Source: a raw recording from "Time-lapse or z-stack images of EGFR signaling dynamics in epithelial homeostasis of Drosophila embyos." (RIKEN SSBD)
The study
Olympus FV1000 confocal imaging of Drosophila embryos from about stage 10-12 onward, made to ask how EGFR-ERK signalling and contact with the vitelline membrane bear on epithelial integrity. Control and zygotic Egfr[f24] mutant embryos were imaged intact or after infrared laser wounding; mutant tissue was also cultured as fragments.

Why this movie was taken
It is one of the fragment cultures, a close-up. Tissue from a stage 11-12 Egfr[f24] embryo was freed of the vitelline membrane and cultured in Schneider's medium with 10% serum on poly-L-lysine glass, epidermal apical side towards the glass. Imaging began within 1 h of dissection; no laser wound is mentioned. Top: Par6-GFP (apical epithelial junctions), grey. Middle: same field, Par6-GFP green, histone-RFP (chromatin) magenta. Both are maximum projections of 65 planes 0.5 µm apart, so depths are merged. Bottom: 1 µm thick x-z section along the horizontal centre line, coverslip side up. 0.187 µm/pixel. 62 frames, every 5 min, 0 to 305 min; time 0 is the first frame, not a developmental stage. Nine wholly black frames are missing data. Lightly smoothed, gamma 0.7, no bleaching or drift correction.

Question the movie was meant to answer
How do the epidermal junctions, nuclei and tissue layer of an EGFR mutant behave over time in the absence of the vitelline membrane?

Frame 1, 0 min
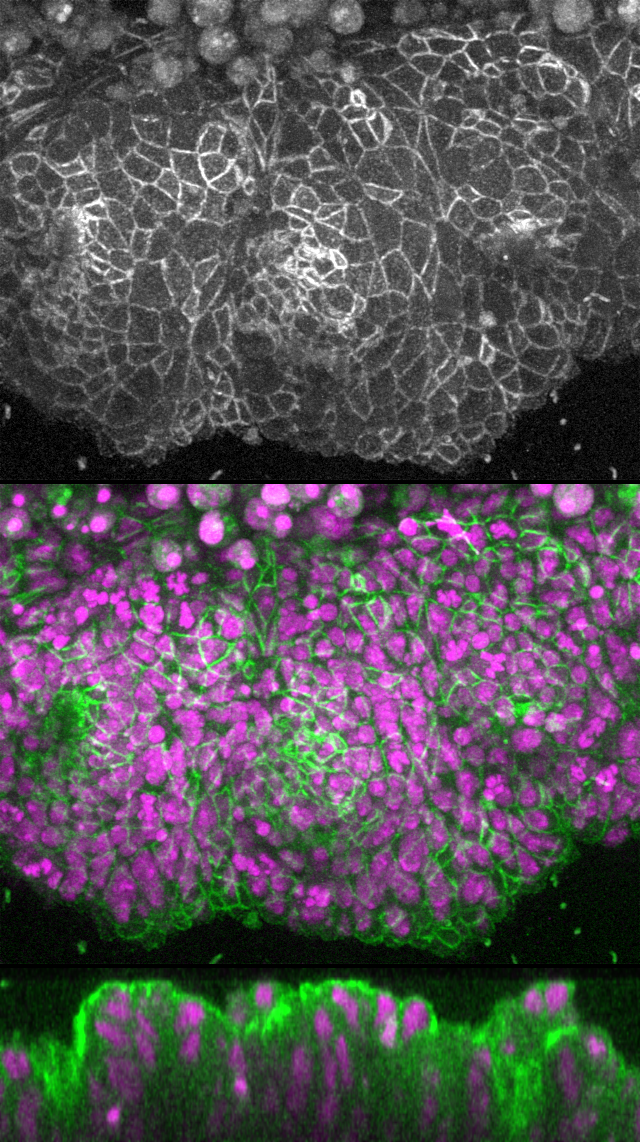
This is embryonic epidermis, a single-layered epithelium whose cells are tied together by apical junctions. Par6-GFP marks the apical junctional region and histone-RFP the chromatin. In other work, EGFR-ERK signalling keeps epidermal cells alive by holding down the pro-apoptotic gene hid (PMC6231689), and helps drive tracheal invagination (PMC6707767). Here the zygotic receptor is mutant and the vitelline membrane, which normally confines the embryo's apical surface, is gone. The experiment asks whether the sheet can hold together without either.

At the start, the epithelium is still largely continuous and polarised. Par6 outlines a nearly unbroken cell mosaic, and in section it lines the coverslip-facing surface above columnar nuclei. The sheet bulges into domes separated by furrows. Three Par6-rich patches lie about 39 and 45 µm apart, roughly one segment; the outer two coincide with Par6 reaching deep into the tissue, so they are probably tracheal pits or other segmental invaginations.

The tissue is also dividing and perhaps already stressed. About ten lobed or bar-shaped condensed figures look like mitotic chromosomes, while smaller, smoothly round, bright bodies suggest apoptotic fragments, some perhaps inside phagocytes; the projection merges depths. Large round cells without junctional outlines line one margin, possibly detached cells or exposed internal ones. One frame cannot separate mutant death from dissection damage.

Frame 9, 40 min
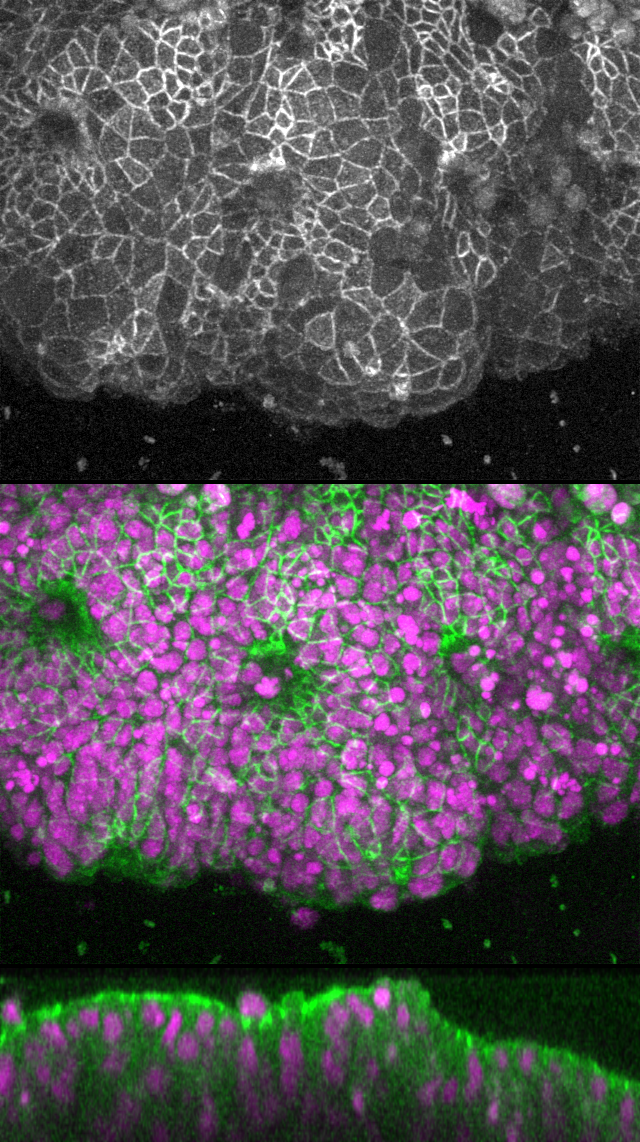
The epidermis stays joined and polarised while actively dividing and reshaping, so losing EGFR and the vitelline membrane has not made the sheet fall apart. Cells are finishing a round of mitosis: lobed or bar-shaped condensed figures number roughly 8 to 14 at a time up to 20 min, some inside enlarged Par6 outlines, and fall to one or two by 40 min. Over the same period the middle Par6-rich patch sinks in. Its raised cells give way by 15-20 min to crowded, narrow Par6 outlines, and by 35-40 min these converge radially on a dark-centred hollow resembling the neighbouring pit. This supports segmental, probably tracheal, invagination.

In other embryos, mitotic rounding can drive tracheal invagination alone or together with EGFR signalling (PMC6707767), so division might help the hollow form without the receptor. An elongated condensed figure at 35 min and a lobed one at 40 min, both at the mouth, fit dividing cells there. Apical narrowing, or bending of the unconfined sheet, could also contribute.

Par6 still lines the coverslip-facing surface. That surface looks smoother, but the tissue has slid nearly 20 µm under the fixed section line, so true flattening is uncertain. Near the third patch, junctional outlines become sparse and rounded bodies appear, perhaps local detachment or debris.

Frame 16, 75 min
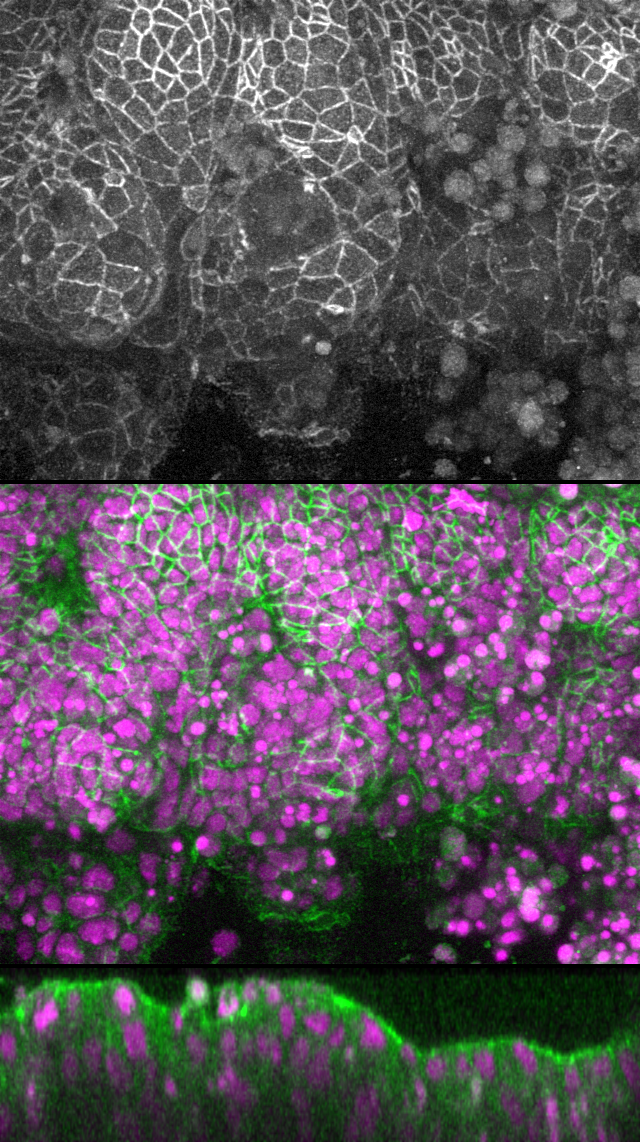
The epidermis is splitting into two fates: coherent junctional domes and regions of rounded, apparently dying cells. Around the third Par6-rich patch, the few rounded bodies have become a cluster with diffuse Par6, no shared junctional outlines and compact chromatin balls. Small, smoothly round chromatin bodies roughly double across the field, from about 15-20 at 40-45 min to about 40 at 70-75 min, long after most mitotic figures have gone. That strengthens the case for apoptosis, probably from lost EGFR survival signalling, although dissection damage or corpse-filled haemocytes could contribute.

Elsewhere the sheet holds, with sharp Par6 mosaics on bulging domes and deepening grooves between them. The middle hollow has narrowed into a Par6-rich cleft; the lobed chromatin at its mouth at 45 min is followed by small compact balls at 60-65 min. In section, a round cell sits outside the Par6 line in a notch, suggesting apical extrusion.

Below the former margin, new lobes and another condensed-cell cluster appear between 45 and 60 min. The surface of the main sheet keeps nearly the same depth across that unrecorded gap, so a change of focus is unlikely to have brought them into view. Whether they spilled out or rose from deeper is hidden; the lobes then expand steadily through 75 min.

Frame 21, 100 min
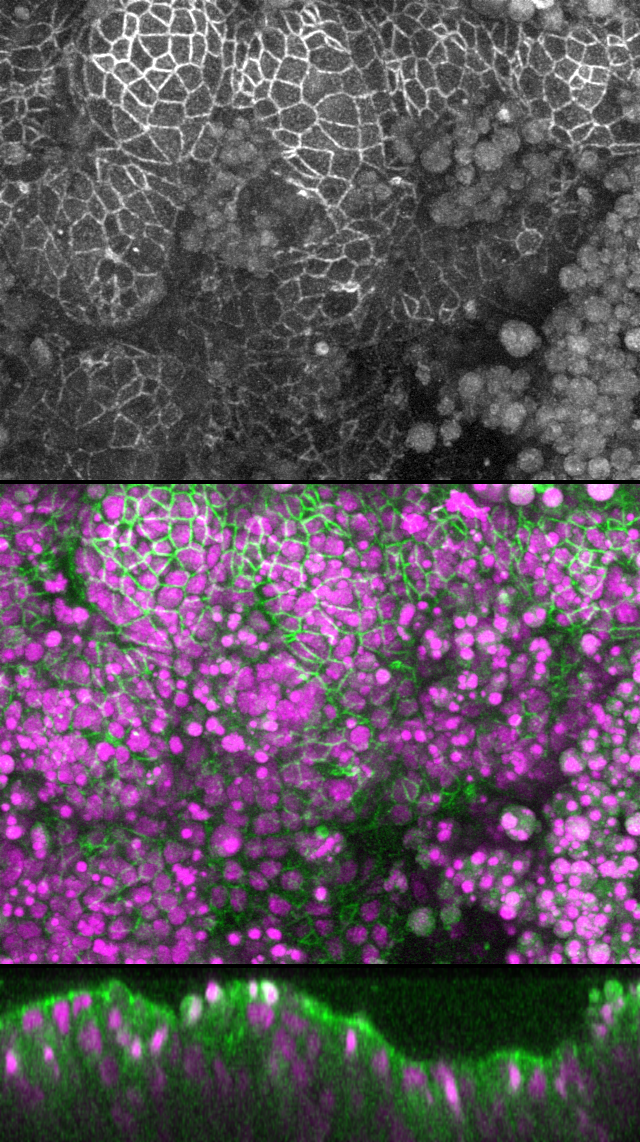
The mutant epidermis is now shedding cells at a second site, while its junctional domes stay intact. Rounded cells with diffuse Par6 and compact chromatin accumulate from 80 min around the former middle cleft, and by 100 min they form a cluster about 45 µm from the first. That near-segmental spacing suggests that cells around the invaginations may be especially vulnerable, perhaps because pit cells lacking EGFR signalling lose survival cues or adhesion. Against this, embryos lacking EGFR switch on hid and caspase in most of the epidermis (PMC6231689), so the pits may only be where dying cells leave or collect. In section, several round cells now lie outside the Par6-lined surface, strengthening the case for apical extrusion, although death itself is inferred.

A larger mass of similar cells also advances from the field edge. Its coverslip-side position in section and its rapid arrival suggest displaced, already detached cells, possibly with corpse-laden haemocytes, rather than local death alone.

Meanwhile, the lower lobes expand and fill much of the gap with Par6-outlined cells. Surviving epithelium is probably spreading or bulging toward the glass, so tissue loss and cohesive movement proceed together.

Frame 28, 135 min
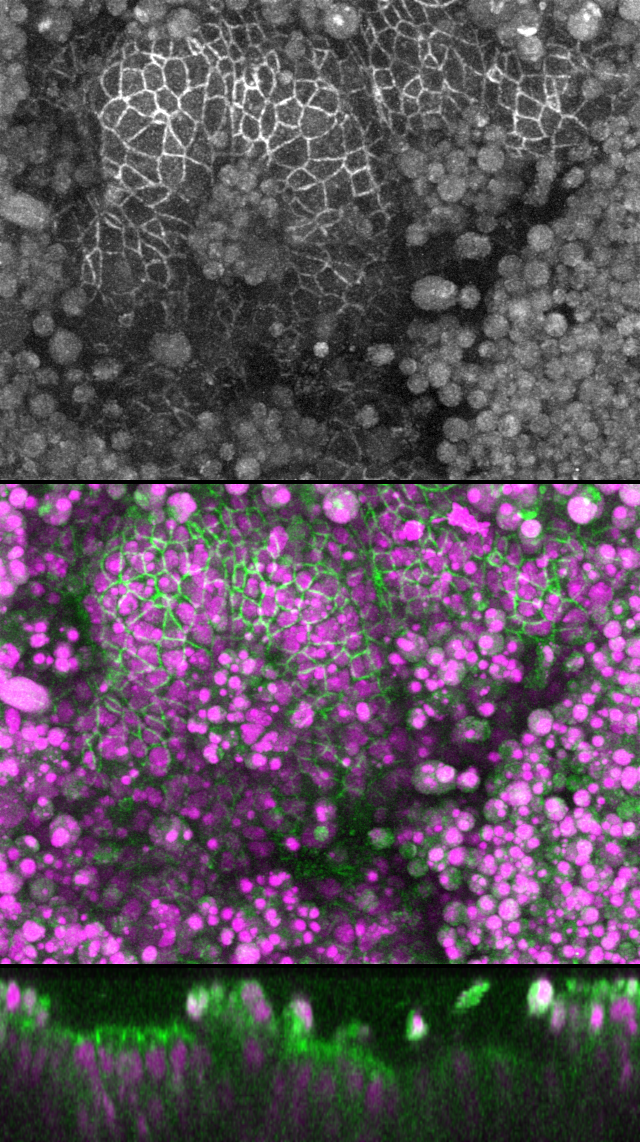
The epithelium is retreating to a few junctional domes and beginning to sink from the glass, while loose, rounded cells take over the surface. The upper domes keep sharp, continuous Par6 outlines throughout, but from about 115 min they slide away from their upper margin. In section the Par6 surface drops from about 7 to 13 µm depth by 135 min. Loose cells at the glass stay near 4-5 µm, so the tissue itself is moving. The lower lobes, still outlined at 120 min, fade from 125 min, leaving sparse Par6 traces by 135 min. Their expansion, which I read as epithelial spreading, did not last; sinking probably explains much of the fading, though junction loss or covering cells may add to it.

The middle cluster becomes a mound of separate round cells projecting toward the glass, consistent with continued extrusion and partly exaggerated by the sheet sinking around it. The advancing mass moves about 11 µm inward, and more rounded cells appear along other margins. In section, many lie above the Par6-lined surface, some across a clear gap, supporting displaced cells over local death alone.

A large cell holding several chromatin bodies travels about 17 µm toward the domes, ahead of the mass, and by 135 min appears elongated beside another: probably a corpse-laden haemocyte, although fragmentation of a dying cell is possible.

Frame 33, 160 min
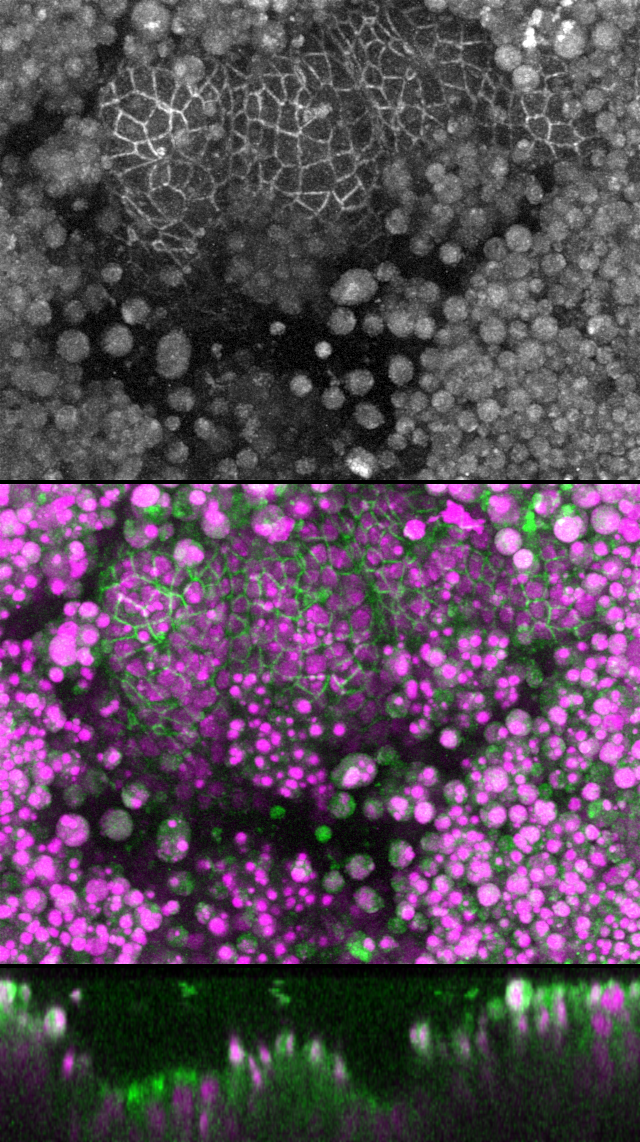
The surviving epithelium is drawing away from the glass as a polarised sheet, while rounded cells remain near the coverslip. In section, the Par6-lined surface under the left dome sinks a further 10 µm, from about 13 to 24 µm, widening the space above it. Loose cells at the glass keep their depth, which excludes focus drift, and the domes slide toward the section line, which should bring their higher parts into it rather than lower ones. The upper domes keep closed junctional mosaics, but their edges look steeper, so the fragment is probably contracting or curling, with settling as an alternative. The sheet may be pulling inward because it has lost anchorage where cells were shed.

The lower lobes lose their last Par6 traces, and their chromatin dims too. That favours withdrawal or covering over selective junction loss. The middle cluster sinks with the sheet, so it is probably still attached rather than wholly shed. Its chromatin remains in compact balls, consistent with apoptosis.

The large multi-chromatin cell travels about 13 µm while the neighbouring mass advances only about 5 µm, rounding and elongating again, which strengthens the haemocyte reading. Other round cells scatter from the detached mass into the cleared space, by migration or passive drift.

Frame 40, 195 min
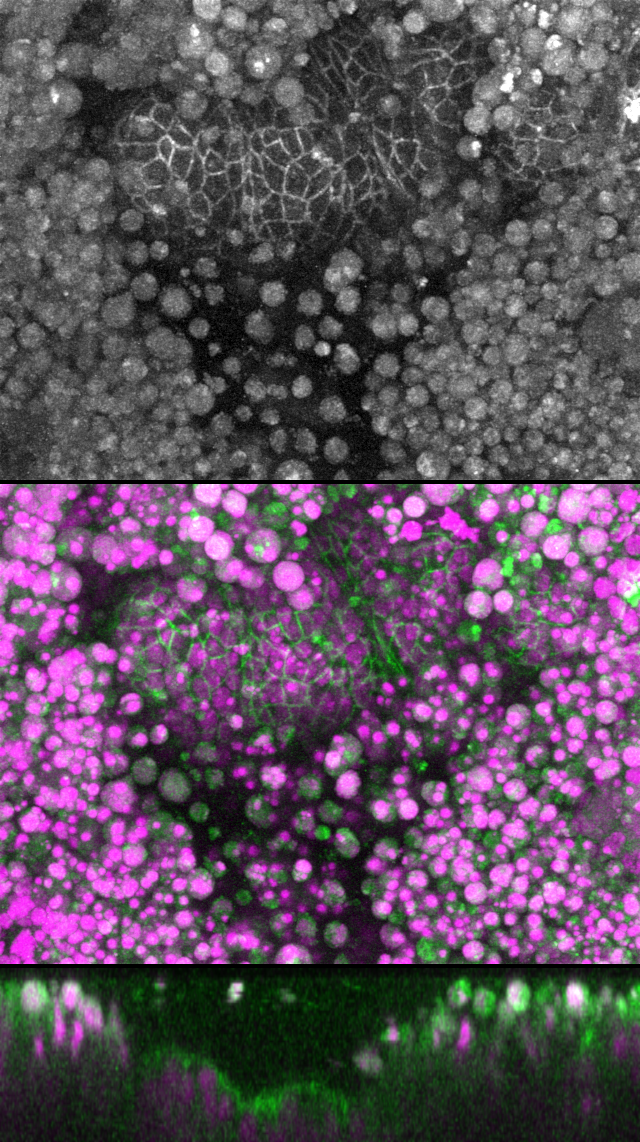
The surviving epithelium is being confined to a shrinking, folded island, and its dying flank is breaking up. The middle cluster, still compact at 160-170 min, has dwindled by 190 min and is scattered by 195 min, while its mound disappears from the section. This weakens my view that it remained attached: its cells were probably released, although some may have been carried below or out of the section line.

The neighbouring domes keep connected Par6 mosaics, so polarity and adhesion outlast loss of the adjoining cells. They pack into a more continuous band as the left dome's lower tail retracts. On the other side, narrow, aligned Par6 outlines line a persistent groove, suggesting that contraction or compression folds the sheet. The Par6-lined surface remains deep and curved, favouring curling, though settling is possible.

Loose cells meanwhile invade the space from the sides and cover the domes' upper margin. The gap in section narrows as they advance. Several contain multiple chromatin bodies, consistent with corpse-laden haemocytes, but migration and passive crowding cannot be separated.

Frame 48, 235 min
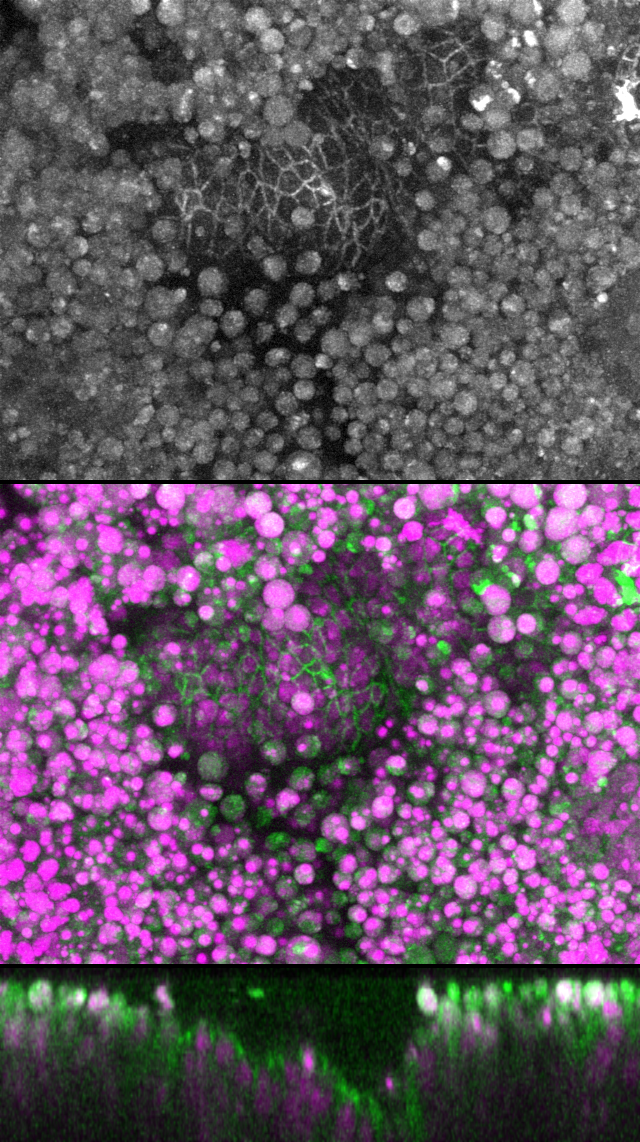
The surviving epidermis still holds together, but its visible island is shrinking and repeatedly changing shape as loose cells close over it. At 205-210 min the two domes form one mosaic; by 215 min strongly Par6-outlined cells of the left dome form a rounded cap, cut off from the central dome by a deep groove. The change reverses: at 225 min outlines again run across both domes, then those on the left become sparser by 230-235 min. Nuclei beneath them stay in place with ordinary chromatin, so the sheet probably buckled and flattened under tissue contraction. Some local junction loss is possible, but the cap was not shed.

The central cells keep a closed, narrow-celled mosaic, so adhesion and polarity persist there. In section the Par6 line has become a lopsided trough, shallow on one flank and steep on the other, and its signal is patchier. The shallow flank has risen from about 18 to 12 µm, but the left dome has also slid about 5 µm toward this plane, so the rise may only reflect a higher part of the dome entering it.

Loose cells fill most of the space below and bury the small outer dome. At the glass they form nearly level rows, and the gap between the rows narrows from roughly 63 to 53 µm, consistent with spreading or crowding along the coverslip.

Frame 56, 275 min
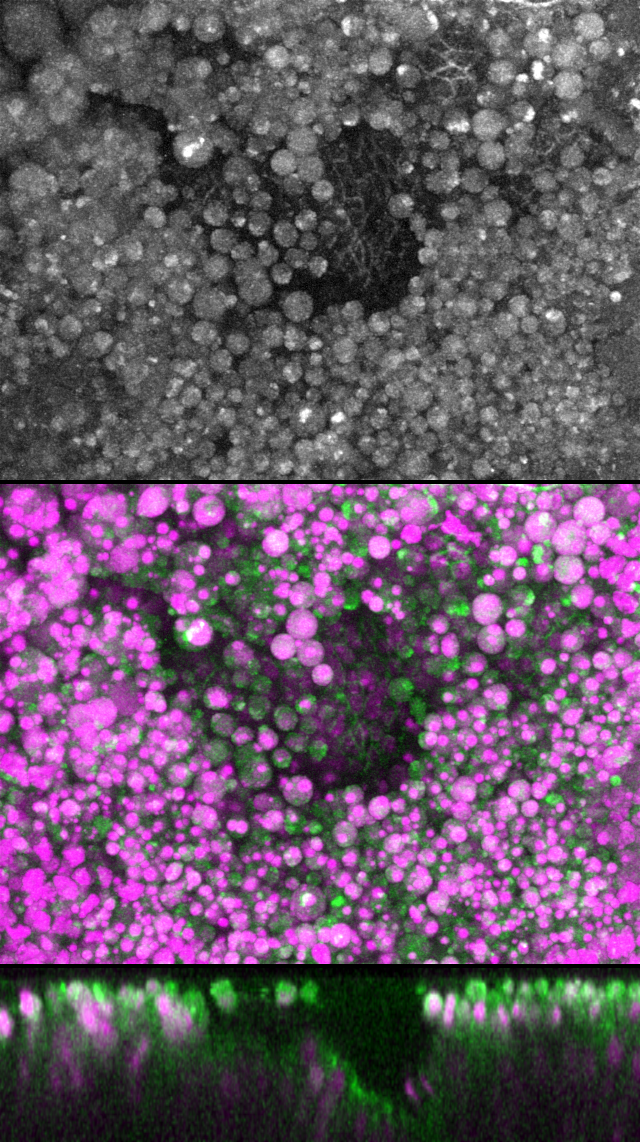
The surviving epidermis is disappearing from view as a deepening fold beneath loose cells, rather than clearly disintegrating. At 240 min the left flank again shows a bright, closed Par6 mosaic, and at 250-255 min the section catches a continuous Par6 line running down into the trough. This weakens local junction loss as the cause of the earlier fading there; the tissue was probably turning in and out of view.

From 250 min that mosaic retreats toward the central hollow, and by 275 min only faint, narrow outlines remain on its steep wall. At the glass the opening between continuous rows of loose cells stays near 40 µm until 270 min and is about 33 µm at 275 min, while separate cells dot the flank inside it. The loose cells on the flank side move together toward the fold at roughly 0.3 µm per minute, whereas those across the trough barely move. Such shared motion favours displacement as a sheet, perhaps as tissue contracts beneath, though collective migration is possible. Chromatin under the roof dims with Par6, so shading and depth explain much of the loss, although some junction breakdown remains possible. The small outer dome still shows sharp Par6 outlines between loose cells, evidence that apical junctions can persist there without EGFR or the vitelline membrane.

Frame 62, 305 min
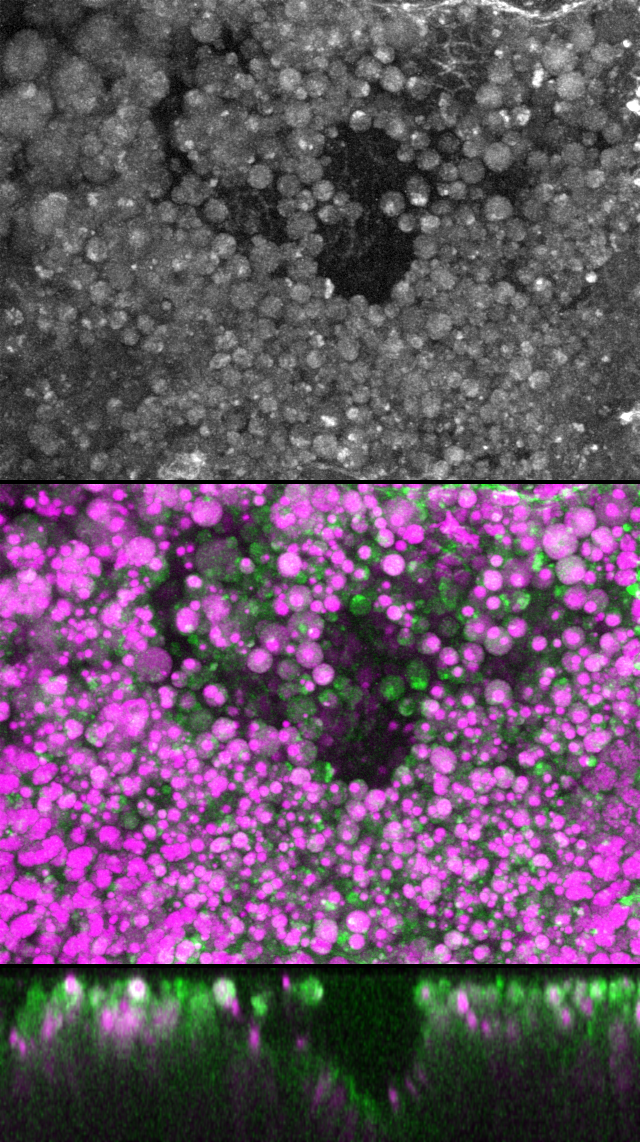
The loose cells first close further over the fold, then stall and rearrange above it. On the flank they crowd together until the continuous cover leaves only about 16 µm open at 285 min; the cover then loosens to roughly 26-32 µm, while the clear strip over the central trough changes little. At 290-295 min a clump on the flank shifts abruptly, by about 12 µm, carrying a bright condensed cell along and leaving a new cleft on its outer side. This shared movement favours displacement as a group, perhaps by deformation of the tissue beneath, although active migration is possible. Below it, the flank-side cells keep creeping toward the fold at roughly the same pace as before.

By 300-305 min a gap beside the trough exposes faint, narrow Par6 outlines, supporting burial rather than complete junction loss on that flank. The trough's own mosaic and its Par6 line in section grow fainter. Loose cells at the glass keep their Par6 brightness to 300 min, so bleaching is an unlikely cause; depth, shading or some junction breakdown remain possible. The small outer dome still has sharp outlines. After five hours, the mutant epidermis has folded and lost cells, yet local junctional integrity persists; without a control, EGFR loss cannot be separated from lost confinement or dissection.

